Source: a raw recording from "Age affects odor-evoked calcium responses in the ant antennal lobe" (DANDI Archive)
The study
The authors image odour-evoked calcium signals in the antennal lobe of living clonal raider ants (Ooceraea biroi) and ask whether odour coding differs between about two-week-old, nurse-like and two-month-old, forager-like workers. Ants received five general odorants, two alarm pheromones or paraffin oil solvent; odours were at 3% or 48%.

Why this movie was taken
It is one trial of that collection, not chosen for its content: a 61-day-old worker (ant5, 11 January 2023) given 3% propionic acid, triggered from 2.4 to 7.4 s. GCaMP6s in Orco-positive olfactory sensory axons reports calcium in glomeruli (two-photon, right lobe; up lateral, right anterior, though the picture may be rotated or mirrored). Top row: mean of 4 planes 25-70 µm deep; bottom: 4 planes 85-130 µm. Left: fluorescence, contrast set separately per row. Right: dF/F against the first 3 volumes (dark grey none, brighter a rise, black a fall). 40 volumes, 1.21 s apart, 0 to 47.18 s; 0.385 µm per pixel. Only 8 of 33 planes are used, so other glomeruli are missed. Planes are aligned in x and y only; depth shifts can cause flicker or mottling, and bleaching is uncorrected.

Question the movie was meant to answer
Does calcium in this older ant's glomeruli change around the odour, and if so where, when and in which direction?

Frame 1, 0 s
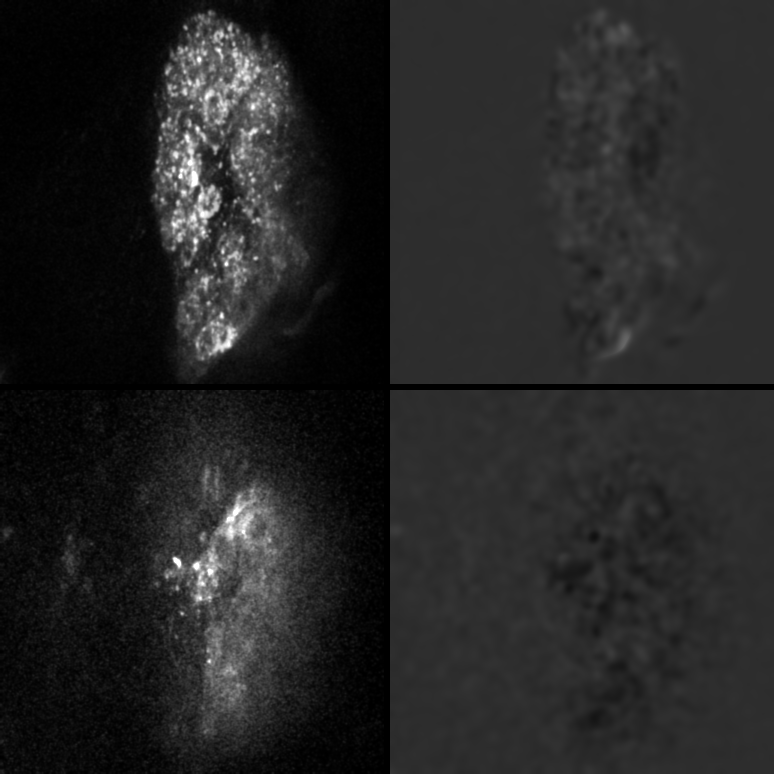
The antennal lobe is at rest, awaiting odour. Its labelled input is the axon terminals of Orco-positive olfactory sensory neurons, which run in from the antenna and end in glomeruli. In insects generally, neurons sharing a receptor converge on the same glomerulus, where they excite projection neurons and engage local interneurons. When odour binding makes these neurons fire, calcium enters their terminals and GCaMP6s brightens, so the signal reports input to the lobe rather than its output.

In the shallower planes the terminals pack the lobe with speckled neuropil, and several glomeruli appear as bright-rimmed rings, probably because axons end densely around their edges. They surround a dim core, likely unlabelled fibres or other neurites. Deeper, signal is weaker and blurrier, with brighter strands that may be axon bundles.

The trial asks which glomeruli 3% propionic acid recruits in this older worker. In other insects, acids are often sensed by ionotropic receptors that do not need Orco, so the labelled response could be sparse.

Before the 2.4 s trigger, dF/F shows only weak mottling and no whole glomerulus rising. The thin bright crescent hugging the nominally medial glomerulus looks more like slight tissue movement at its edge than calcium entry.

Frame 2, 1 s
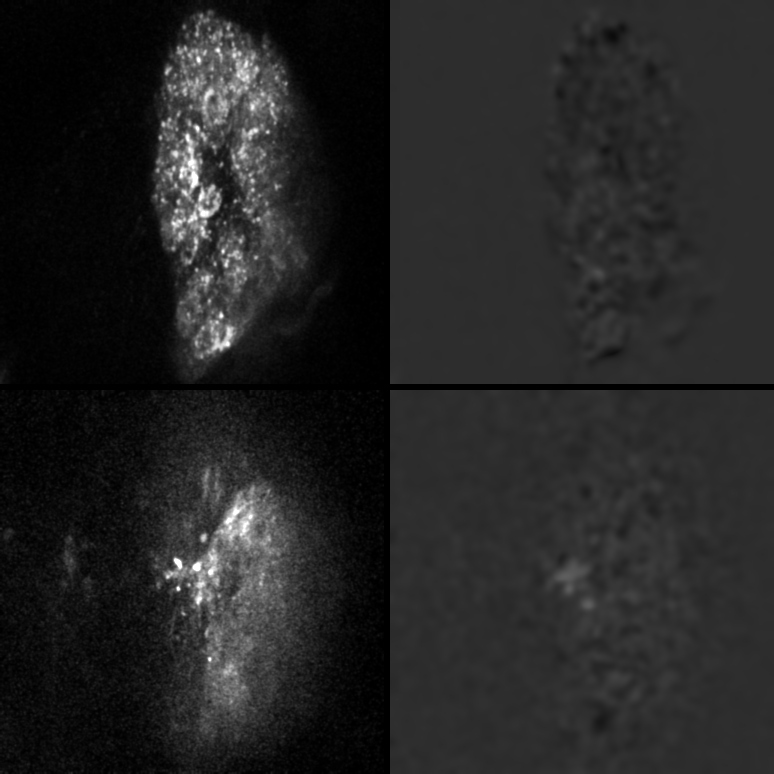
The lobe is still at rest before the odour, and no glomerulus has clearly taken up calcium. The edge of the medial glomerulus, which had the bright crescent, is now dark in dF/F. A reversal within one volume fits that boundary shifting slightly, which strengthens the earlier reading of movement.

The deeper planes reverse too: the cluster of bright spots at the nominally posterior margin was slightly below baseline and is now slightly above it, with more spots in view. These are probably axon terminals or fibres sliding into the sampled planes as the brain shifts in depth. Spontaneous firing could also raise calcium here, since olfactory neurons in other insects fire without odour, but one weak change cannot separate the two. Both volumes also belong to the three-volume baseline, so opposite deviations around their mean are expected. This flicker sets the level that an odour response must exceed and outlast.

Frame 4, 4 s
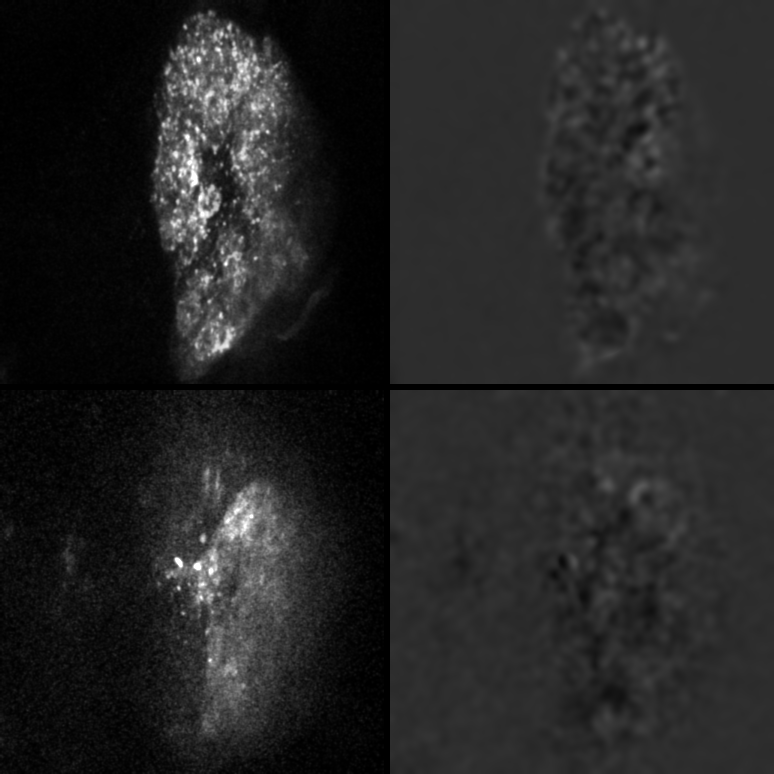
The odour valve has now been open for just over a second, but no glomerulus has clearly taken up calcium as a unit. Odour still has to reach the antenna, the sensory neurons have to fire, and GCaMP6s has to brighten, so a weak response could still be building.

Mottling is stronger in both depth ranges, with bright and dark patches side by side. A pale rim follows the shallow lobe's posterior edge, and another partly outlines the medial glomerulus, whose interior is slightly dim. A ring-shaped glomerulus in the lateral lobe has also lost definition. Together these suggest that the tissue moved, probably in depth. This is also the first volume outside the baseline, so larger deviations are expected.

In the deeper planes, a small bright arc has appeared around a dark spot in the anterolateral neuropil, near the bright strands. It could be an early response at a glomerular rim, but the shift explains it equally well unless it persists and fills in.

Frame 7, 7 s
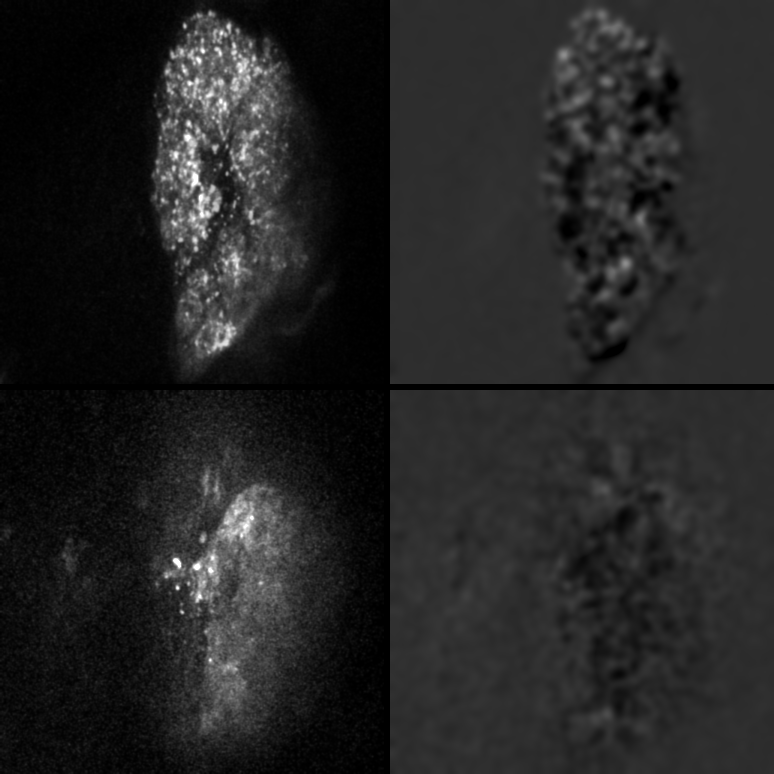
The odour pulse is almost over, and still no glomerulus has filled with calcium as a unit, so 3% propionic acid has evoked no clear rise so far in the sampled Orco-positive terminals. Two patches on the posterior side of the central ring have begun to lose signal, each by roughly 16%, and the medial glomerulus by about 10%. Shallow mottling has grown steadily, but its bright specks sit beside dark ones and most patches are smaller than whole glomeruli. The central ring of terminals has smeared, the thin process outside the lobe has blurred, and the medial glomerulus has a black crescent at its edge. This pattern fits the lobe drifting through the imaging planes, perhaps from muscle or haemolymph movement, and a weak response could be hidden beneath it.

In the deeper planes, the anterolateral arc vanished within one volume and dark spots followed nearby, so it was probably not an odour response. The posterior spots brightened for a single volume, then returned to or below baseline. The deep neuropil is now slightly dim overall; depth shift or bleaching explains this more simply than odour-driven inhibition of the terminals.

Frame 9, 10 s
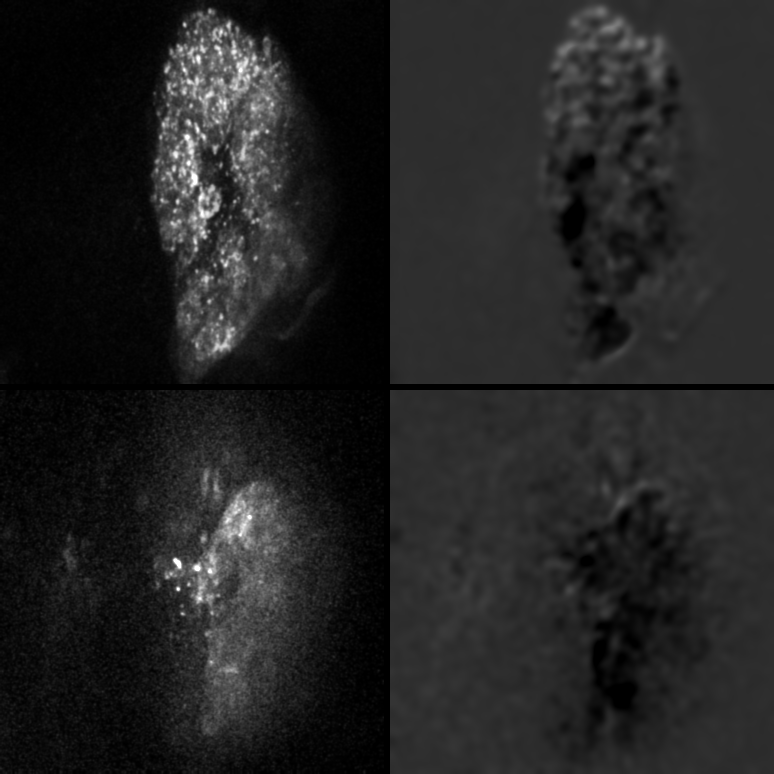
The lobe partly returns to its earlier position just as the odour ends: the fine mottling that built through the pulse drops by about a third between 7 and 8 s, and the thin process outside the lobe regains definition. Much of that mottling was therefore movement. No glomerulus shows a calcium rise during the pulse or in the two volumes since.

What outlasts the mottling is a fall. Two dark patches on the posterior side of the central ring have grown from spots that began to dim during the pulse and are now close to glomerulus size, at roughly 25 to 35% below baseline. The medial glomerulus has dimmed across much of its area, and the deep neuropil has darkened over successive volumes, most strongly medially.

The causes may differ between places. The posterolateral of the two patches also falls by about 20% by 8 s in a second 3% propionic acid trial of this ant, but only about half as much with ethylpyrazine. Odour-linked suppression is possible there, since in other insects GABAergic interneurons can reduce calcium entry at sensory terminals. The medial glomerulus dims at least as much with ethylpyrazine, so tilt, sinking or bleaching suits it better; pale rims beside it and at the deep anterolateral margin agree with displacement. Recovery after odour offset would favour suppression, but not prove it.

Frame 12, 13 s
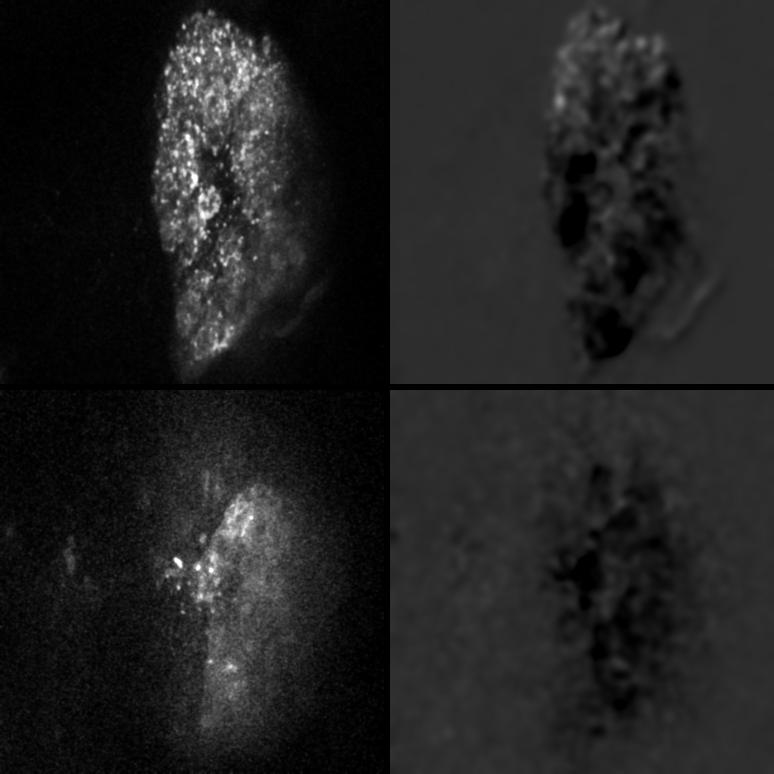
More than 5 s after odour offset, the shallow terminals are still losing signal rather than recovering. The two glomerulus-sized falls posterior to the central ring have deepened and almost join, the medial glomerulus is darker through most of its interior, and by 12 s another fall has formed between it and the ring. No glomerulus shows a calcium rise.

Falls that keep growing this long after the odour fit poorly with brief inhibition, although slow GABA-B-type suppression of terminals could outlast a stimulus. The medial glomerulus lost its pale rim at 11 s, so a sideways edge shift no longer explains its dimming well.

A depth change or tilt still can: the lateral shallow lobe stays slightly above baseline, the thin process outside the lobe changes position and sharpness, and the deep dimming relocates, easing medially while darkening at the posterior spot cluster. Bleaching may add to the falls, but would not by itself make such patches.

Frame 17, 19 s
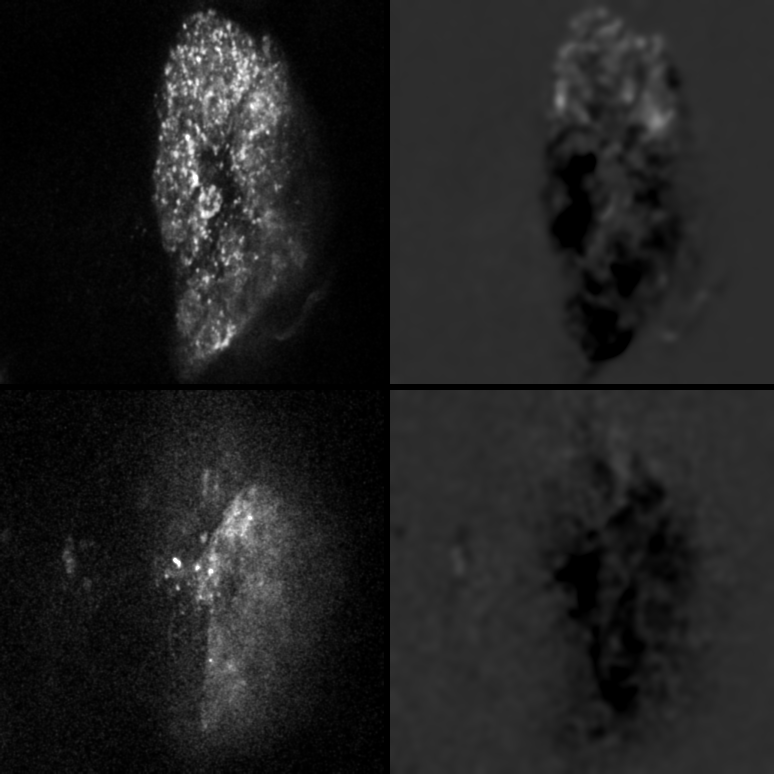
A glomerulus in the anterolateral neuropil has begun to brighten and stays bright, the first sustained rise in the trial. It was near baseline at 16 s; its brightest part is about 20% above baseline at 17 s and 36% at 19 s, when the patch is about 10 µm across and close to glomerulus size. Calcium is probably entering these terminals. In a second 3% propionic acid trial of this ant, the same glomerulus starts rising in the same volume, whereas in an ethylpyrazine trial it dims instead. A glomerulus tilting into the sampled planes remains possible, since a dark seam beside it has become clearer.

The onset is about 14 s after the valve opened and 9 s after it closed, too late for the kinetics of GCaMP6s alone. Propionic acid may reach the antenna slowly: carboxylic acids rise and clear sluggishly in other olfactometers [PMC5579735]. Responses that begin after odour offset also occur in fly sensory axons [PMC5960692].

Elsewhere the medial and posterior lobe still loses signal. The two posterior falls have merged, and the medial glomerulus's fall has widened. A faint structure posterior to the deep lobe moves from slightly below to slightly above baseline, while the deep medial dimming deepens, eases and returns, so the tissue is still shifting in depth, with bleaching possibly adding to the falls.

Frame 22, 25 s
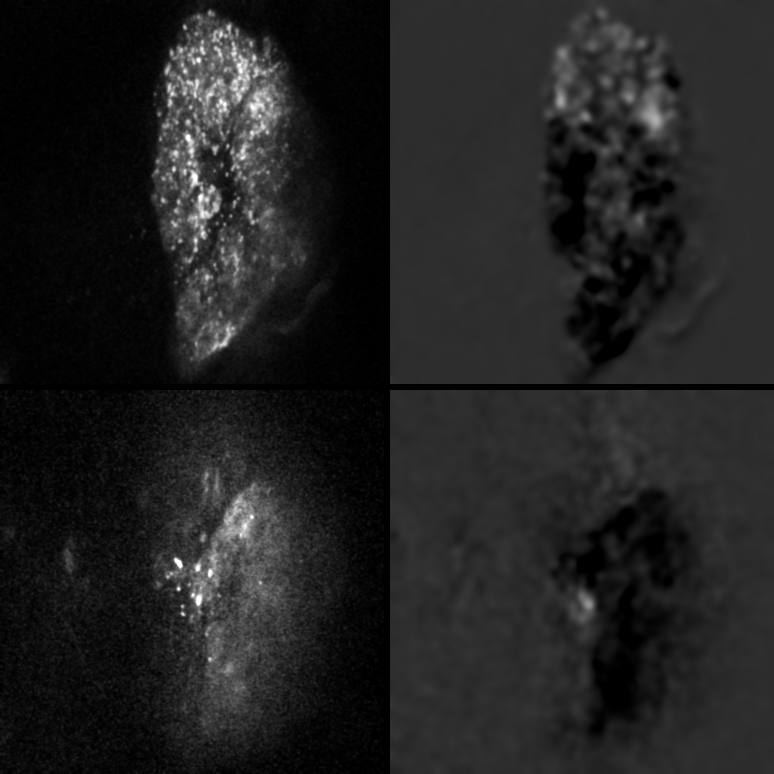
The deep lobe appears to shift abruptly between 21 and 22 s, while the anterolateral glomerulus goes on brightening smoothly. A bright patch appears just medial to the posterior spot cluster at 22 s and strengthens through 25 s, where new bright puncta show in the fluorescence. In the same volume, the medial deep neuropil darkens sharply and its crisp posterior border blurs. Paired gain and loss in neighbouring tissue fits axons or terminals sliding into focus as the neuropil slides out. Calcium entering previously dim terminals is possible, but this patch does not appear in this ant's second propionic acid trial.

In the shallow lobe, the brightest part of the anterolateral glomerulus climbs from about 40% to 56% above baseline between 21 and 25 s, without a step when the deep tissue moves. That independence suits calcium still building in its terminals better than displacement. The medial and posterior falls persist; they spread and become more speckled. The thin process outside the lobe also gains a bright line beside a dark one, the signature of displacement. Bleaching may deepen the falls.

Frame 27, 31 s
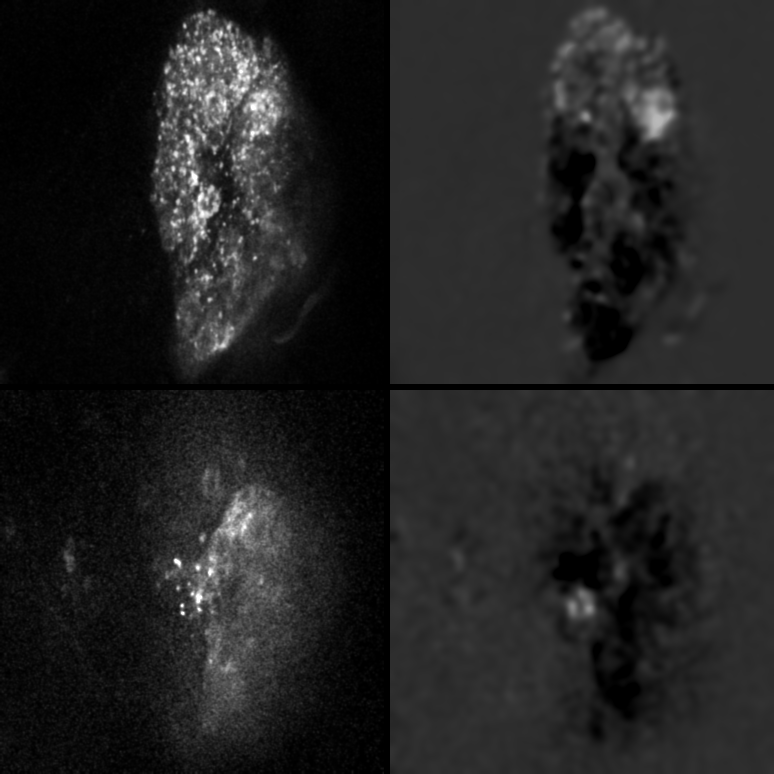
The shallow lobe now has one glomerulus-sized gain: the anterolateral patch rounds out and fills by about 28 s, its brightest part reaching roughly 70% above baseline, then stays high through 31 s. Its shape is what calcium entry into one glomerulus's terminals would give. Staying high more than 23 s after odour offset does not rule this out: in this ant's ethylpyrazine trial, a different, deeper glomerulus also brightens and stays bright for tens of seconds. Lingering odour, continued firing or slow calcium clearance could each sustain it; a glomerulus settling into the sampled planes is now the less likely reading.

The deep planes do show movement. Between 27 and 28 s the medial neuropil's fall softens, while a solid loss consolidates across the lateral part of the posterior spot cluster, beside the persistent gain at its medial edge. Such neighbouring gain and loss suits axons or terminals being displaced, and both then hold to 31 s.

The medial glomerulus has not recovered. Of the two falls posterior to the central ring, the posterolateral one holds near its deepest, about 36% down, while the posteromedial one has eased from about half its signal lost to about 30%. The dF/F picture hides this, because it is already black at a 25% fall. Bleaching alone would not ease; movement or partial release from suppression could.

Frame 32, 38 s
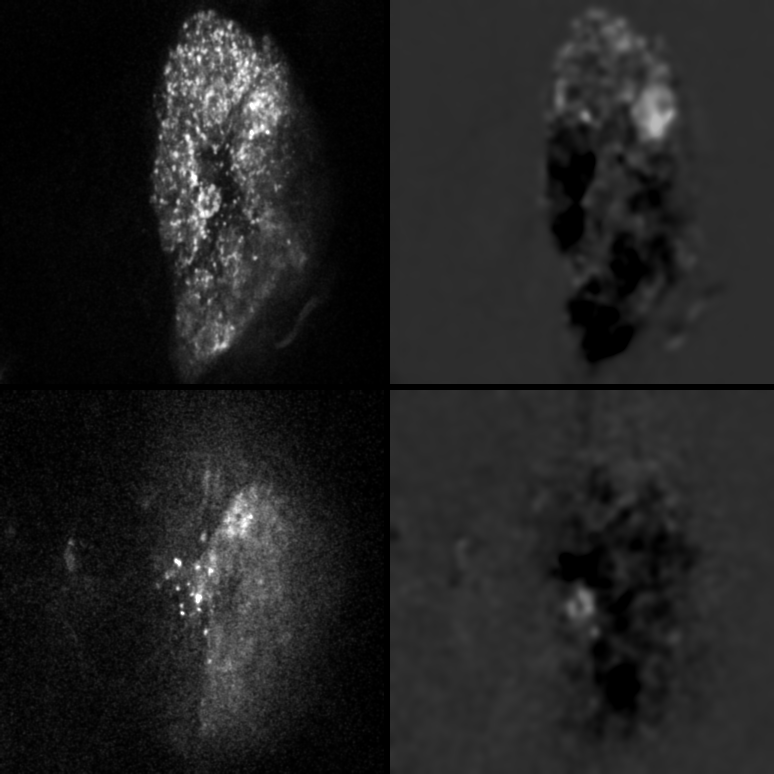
The shallow lobe holds its new pattern about 30 s after odour offset, while the deeper tissue still shifts. The anterolateral glomerulus plateaus at roughly 70% above baseline in its brightest part, and its gain now has a dimmer spot inside, like the rimmed glomeruli seen at rest. That texture is what calcium held high in terminals around a core would give, and the plateau stays level while tissue below it moves. A glomerulus parked in the sampled planes could also look this way, but the same rise and plateau in this ant's second propionic acid trial make a calcium response likelier. The medial glomerulus's fall spreads posteriorly instead of recovering, so it gives no support for brief odour-driven suppression; bleaching may add to it.

In the deep planes, the gain at the medial edge of the posterior cluster fluctuates between volumes without a trend, ending ring-like. By 38 s the anterolateral strands look like a rounder clump, and fine puncta line the neuropil's posterior border, as expected if axons are being cut at a different depth.

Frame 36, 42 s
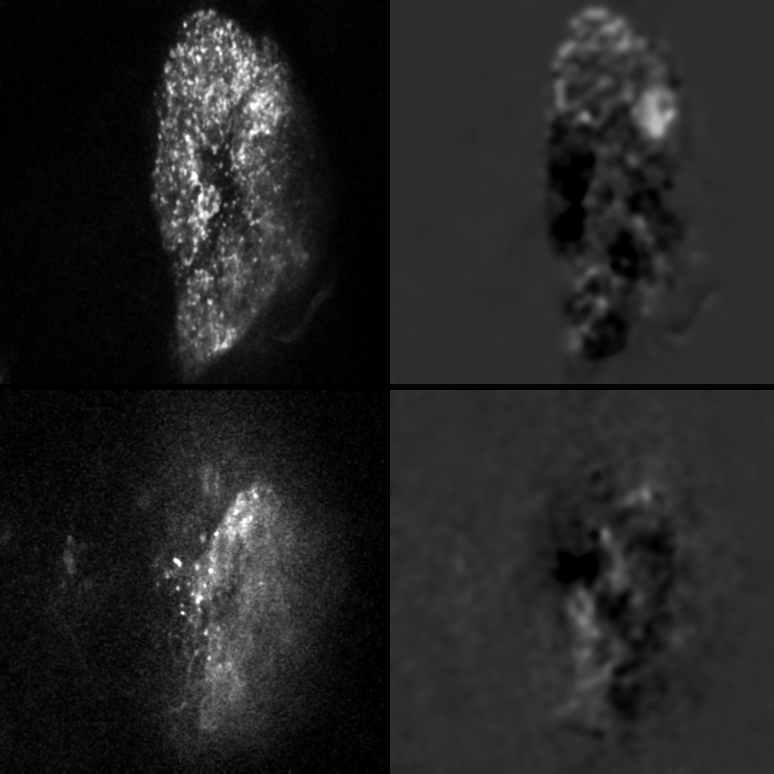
The lobe is moving again, about 33 s after odour offset, and part of the long-lasting fall reverses with it. In the deep planes at 40 s, the gain beside the posterior spot cluster abruptly extends medially along the neuropil's edge. By 41 s the anterolateral margin brightens as a thin arc, and by 42 s fine branching fibres, probably labelled axons, show at the posteromedial border while the medial fall eases. Calcium entry could brighten axons, but lines and rims appearing together across the deep lobe fit new tissue entering the planes better.

In the shallow lobe, the medial glomerulus lightens from 41 s, most clearly in its posterolateral part, leaving a smaller dark area. I said earlier that recovery would favour suppression; recovery this late, in step with deep displacement, instead suggests the glomerulus is tilting back. It also means bleaching alone did not cause its fall. Posterior to the central ring, the posterolateral patch has eased to about 25% below baseline, while the posteromedial one is deepening again, to nearly 40%. The anterolateral glomerulus keeps its plateau through this movement without a step, further evidence that its gain is calcium rather than position.

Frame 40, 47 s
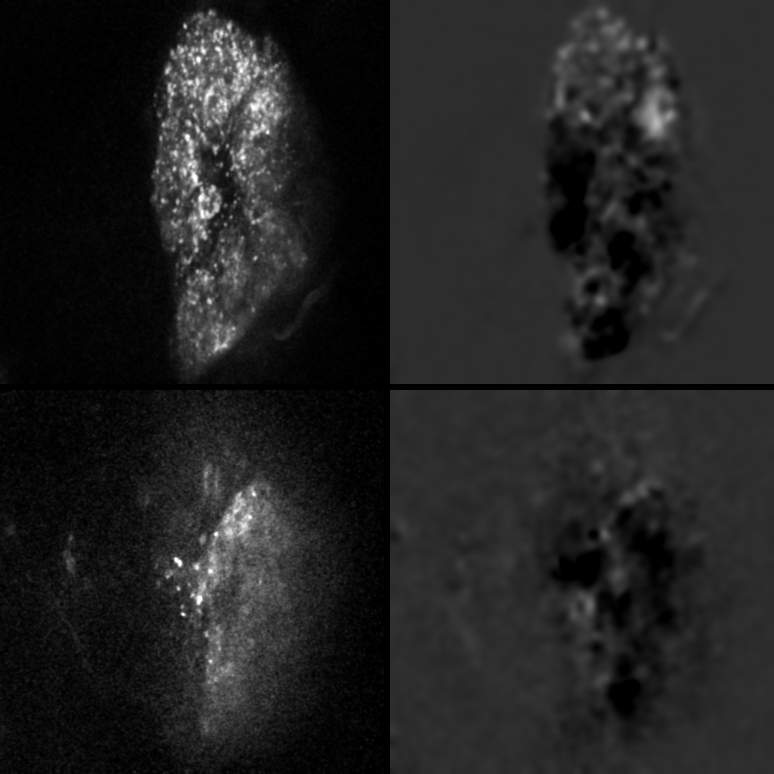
The lobe slips back toward its earlier position, ending the partial recovery seen at 42 s. In the deep planes, the fine posteromedial axons mostly leave focus by 44 s, the gain beside the posterior spot cluster shrinks toward its earlier ring, and the medial fall partly returns, unevenly. The shallow medial glomerulus darkens again from 44 s, so its tilt back was only a brief excursion. Axons and glomerulus reversing together within a volume or two suits displacement better than firing. The process outside the lobe also regains its paired bright and dark lines, weakens at 45 s, then shows them again.

The anterolateral glomerulus is still bright but has begun to decline, its brightest part falling from about 70% to 56% above baseline, as slowly clearing calcium would. Posterior to the central ring, the posterolateral fall has eased to about 23%, while the posteromedial one returns almost to its deepest.

Overall, one sampled Orco-positive glomerulus probably shows a late, long-lasting calcium rise after 3% propionic acid, since it repeats in a second trial of this ant and not with ethylpyrazine. The posterolateral fall repeats too, so odour-linked suppression there stays open. Movement, probably with some bleaching, best explains most other slow changes. Without a solvent trial the link to the odour is not proven, and unsampled glomeruli or Orco-independent acid-sensing neurons could also have responded.

